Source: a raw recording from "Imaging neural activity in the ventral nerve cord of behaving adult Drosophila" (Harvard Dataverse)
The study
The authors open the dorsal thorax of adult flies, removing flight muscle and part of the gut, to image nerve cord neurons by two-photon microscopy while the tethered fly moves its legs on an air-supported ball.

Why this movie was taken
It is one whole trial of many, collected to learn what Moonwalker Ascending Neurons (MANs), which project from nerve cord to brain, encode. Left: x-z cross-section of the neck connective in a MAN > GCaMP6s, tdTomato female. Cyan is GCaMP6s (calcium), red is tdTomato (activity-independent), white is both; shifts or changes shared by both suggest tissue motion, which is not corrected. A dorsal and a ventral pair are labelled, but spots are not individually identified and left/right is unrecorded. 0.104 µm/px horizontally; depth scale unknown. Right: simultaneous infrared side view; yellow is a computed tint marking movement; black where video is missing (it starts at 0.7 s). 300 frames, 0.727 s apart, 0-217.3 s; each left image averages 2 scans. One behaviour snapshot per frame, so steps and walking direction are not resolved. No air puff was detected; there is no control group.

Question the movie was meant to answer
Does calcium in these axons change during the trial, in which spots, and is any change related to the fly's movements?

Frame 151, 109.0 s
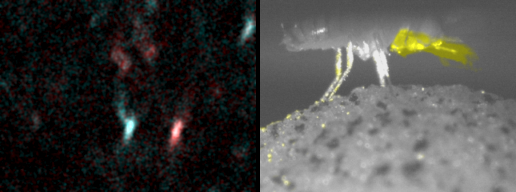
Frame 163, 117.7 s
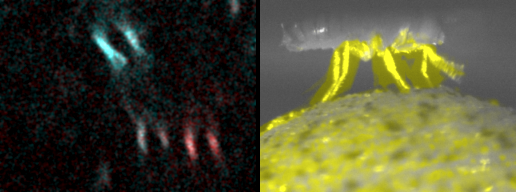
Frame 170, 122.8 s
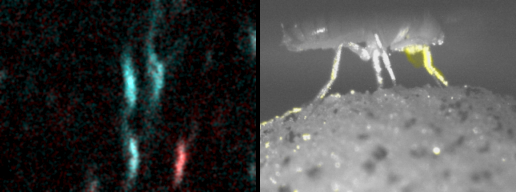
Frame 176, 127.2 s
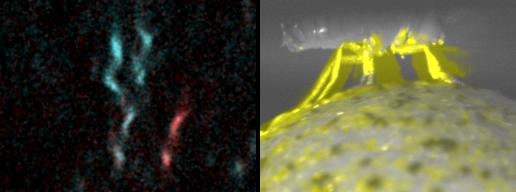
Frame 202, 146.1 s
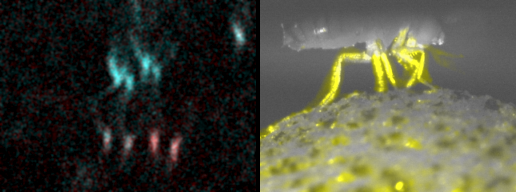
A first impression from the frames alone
Two similar foreleg episodes show opposite calcium states in the two lower axons. Seen: at 109.0 s and 191.9 s the forelegs reach out beneath the head above a nearly still ball while the other visible legs stay planted. At 109.0 s the usually GCaMP6s-rich lower axon surges and its neighbour is tdTomato-dominated. At 191.9 s the neighbour is bright and balanced while its partner is dim and tdTomato-dominated. The upper pair also differs: low at 109.0 s, high at 191.9 s. Shared sway cannot easily produce opposite ratio changes in two axons a short distance apart. Inference: the lower pair may carry lateralised signals, such as which foreleg leads, which side bears load or which turn preceded the action. Alternatively, the signal may depend on behavioural history. The standing middle-leg posture differs between the two episodes, which fits a difference in load. Only two examples are available.

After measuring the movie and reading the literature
Two lower axons vary separately; upper pair locked
In one fly, two lower labelled axons changed calcium largely separately while the two upper ones rose and fell together, so two similar foreleg episodes caught opposite lower axons high; what sets the difference could not be determined.

What drives the difference between the two lower axons could not be tested: the treadmill velocities and a view of both sides are not in these files, and none of the three other movies has two lower axons with usable reference signal. What follows is from one fly and one trial.

Moonwalker ascending neurons carry signals from nerve cord to brain. The first reader saw that in two foreleg episodes over a still ball, opposite lower axons looked active. The pixels agree. At 109.0 s the lower-left ratio is 1.73 and decays to 0.37 within 6 s. From 191.9 to 194.8 s the lower-right stands at the top of its range (0.96) while the left falls to its lowest 1%. It is a looser contrast than a swap: the right axon had also surged just before 109 s, some pixels clip at f151, and only 2 of 4 longer foreleg episodes show these states.

The broader result is that the lower axons are weakly coupled. The upper pair moves together (r=0.96, the value the authors report), the lower pair at r=0.24, or 0.04 once the upper signal is removed. The upper pair is the tighter in 5 of 5 segments of the trial, but lower-pair coupling ranges from 0.06 to 0.61, so full independence would be too strong. Half-profile reliability of 0.97 excludes noise. Averaging two scans per frame is not the cause: frames with little split between scans, and still frames, give the same contrast.

Is the foreleg action responsible? For the left axon nothing suggests it: p is 0.25-0.93 over 18 settings. For the right axon the answer is open. It surged near the start of 3 of 4 longer episodes, with p from 0.02 to 0.51 uncorrected, yet its mean change at onset is nil (p=0.78). At 192 s it rose while the fly still walked. In other movies the measurable lower axon rose at 0 of 1, 2 of 3 and 0 of 4 onsets. With two weakly coupled signals that surge 15 and 18 times, opposite snapshots are unsurprising, and slow indicator decay prolongs them.

Turning, load and leading leg remain possible; my blur-based turning proxy was null but never validated. The lower spots may not be a matched pair.

The source paper, in the passages read, analysed only the dorsal pair. PMC10076225 describes synchronous and asynchronous ascending pairs, including turn-related ones. What is left as new is a weakly coupled lower pair beside a locked upper pair in this line, seen in one fly.

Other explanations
1. The right axon is recruited at the walk-to-foreleg transition: about 20%. FOR: 3 of 4 longer episodes, p down to 0.02. AGAINST: p up to 0.28 with other settings for the same 4 episodes; mean onset change -0.04, p=0.78, rising in 2 of 4; no activity correlation with foreleg action (p=0.19); 0 of 3 other movies show a consistent rise. In fly2 foreleg action goes with lower estimated activity in the lower spots (trial 1827 p=0.01 and 0.06; trial 1823 p=0.01 and <0.01).

2. Lateralised turn, load or leading-leg signal sets the difference: about 25%, overlapping the best explanation. FOR: weak coupling of a probable left-right pair; known turn-related ascending pairs (PMC10076225). AGAINST/untested: blur-streak proxy null (r=0.03, p=0.59), but unsigned and never shown to detect a turn, so it decides nothing.

3. Behavioural history: about 60%, compatible with the best explanation. FOR: f265 rise starts in walking; slow decay. AGAINST: no specific preceding behaviour identified.

4. Motion, averaging, projection or display artefact: about 4%. Each frame averages two scans and is one x-z section, so motion can double or smear spots. AGAINST: frames with a small two-scan split give the same result (228 frames, upper 0.96, lower 0.23), as do 104 still frames (0.95, 0.26); tdTomato is steady at f151 and f265-268; the same processing leaves the upper pair locked. Clipping can distort peak size, not produce opposite trends.

5. The lower spots are not a matched pair: about 25%. FOR: two-fold tdTomato difference; one fly2 lower spot almost lacks tdTomato. This would make weak coupling unremarkable.

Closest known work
PMC10076225 (Chen et al. 2023, opened by passages) is nearest. It includes the MAN line (pushing and backward walking) and reports, in other lines, synchronous walk pairs, asynchronous turn pairs whose difference follows treadmill roll, and sometimes asynchronous eye-groom pairs. Left as new: weak coupling of the lower axons beside a locked upper pair in the MAN line, in one fly. Its Fig. 5h and Extended Data Fig. 9 could not be viewed and may include MAN pairs.

PMC6197219 (source, opened by passages): same recordings and synchronous dorsal pair; ventral pair set aside. DNa01 right neuron accompanies right turns.

PMC7710706 (opened by passages): MDN targets; nothing on ventral MAN activity in those passages.

PMC9605690 (not opened): descending populations, from title and opening only.

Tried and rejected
- Foreleg onset as trigger: left axon at chance in all 18 settings (p 0.25-0.93); right axon inconclusive (p 0.02-0.51), not rejected. My first test alone (7 episodes, one window) was too weak to dismiss it.
- Left-minus-right difference against ball motion, foreleg action, still, stop and start in this movie: all p>=0.17. In fly2 trial 1827 it goes with ball motion (p=0.01), but one axon there almost lacks tdTomato.
- Onset-triggered change in four movies: none reaches p<0.05, with only 1-4 episodes each.
- Turning proxy from blur: null and unvalidated.
- Swap in fly2 and fly3: not measurable.
- Noise, ROI size, spot swap, two-scan splitting, lag: rejected.

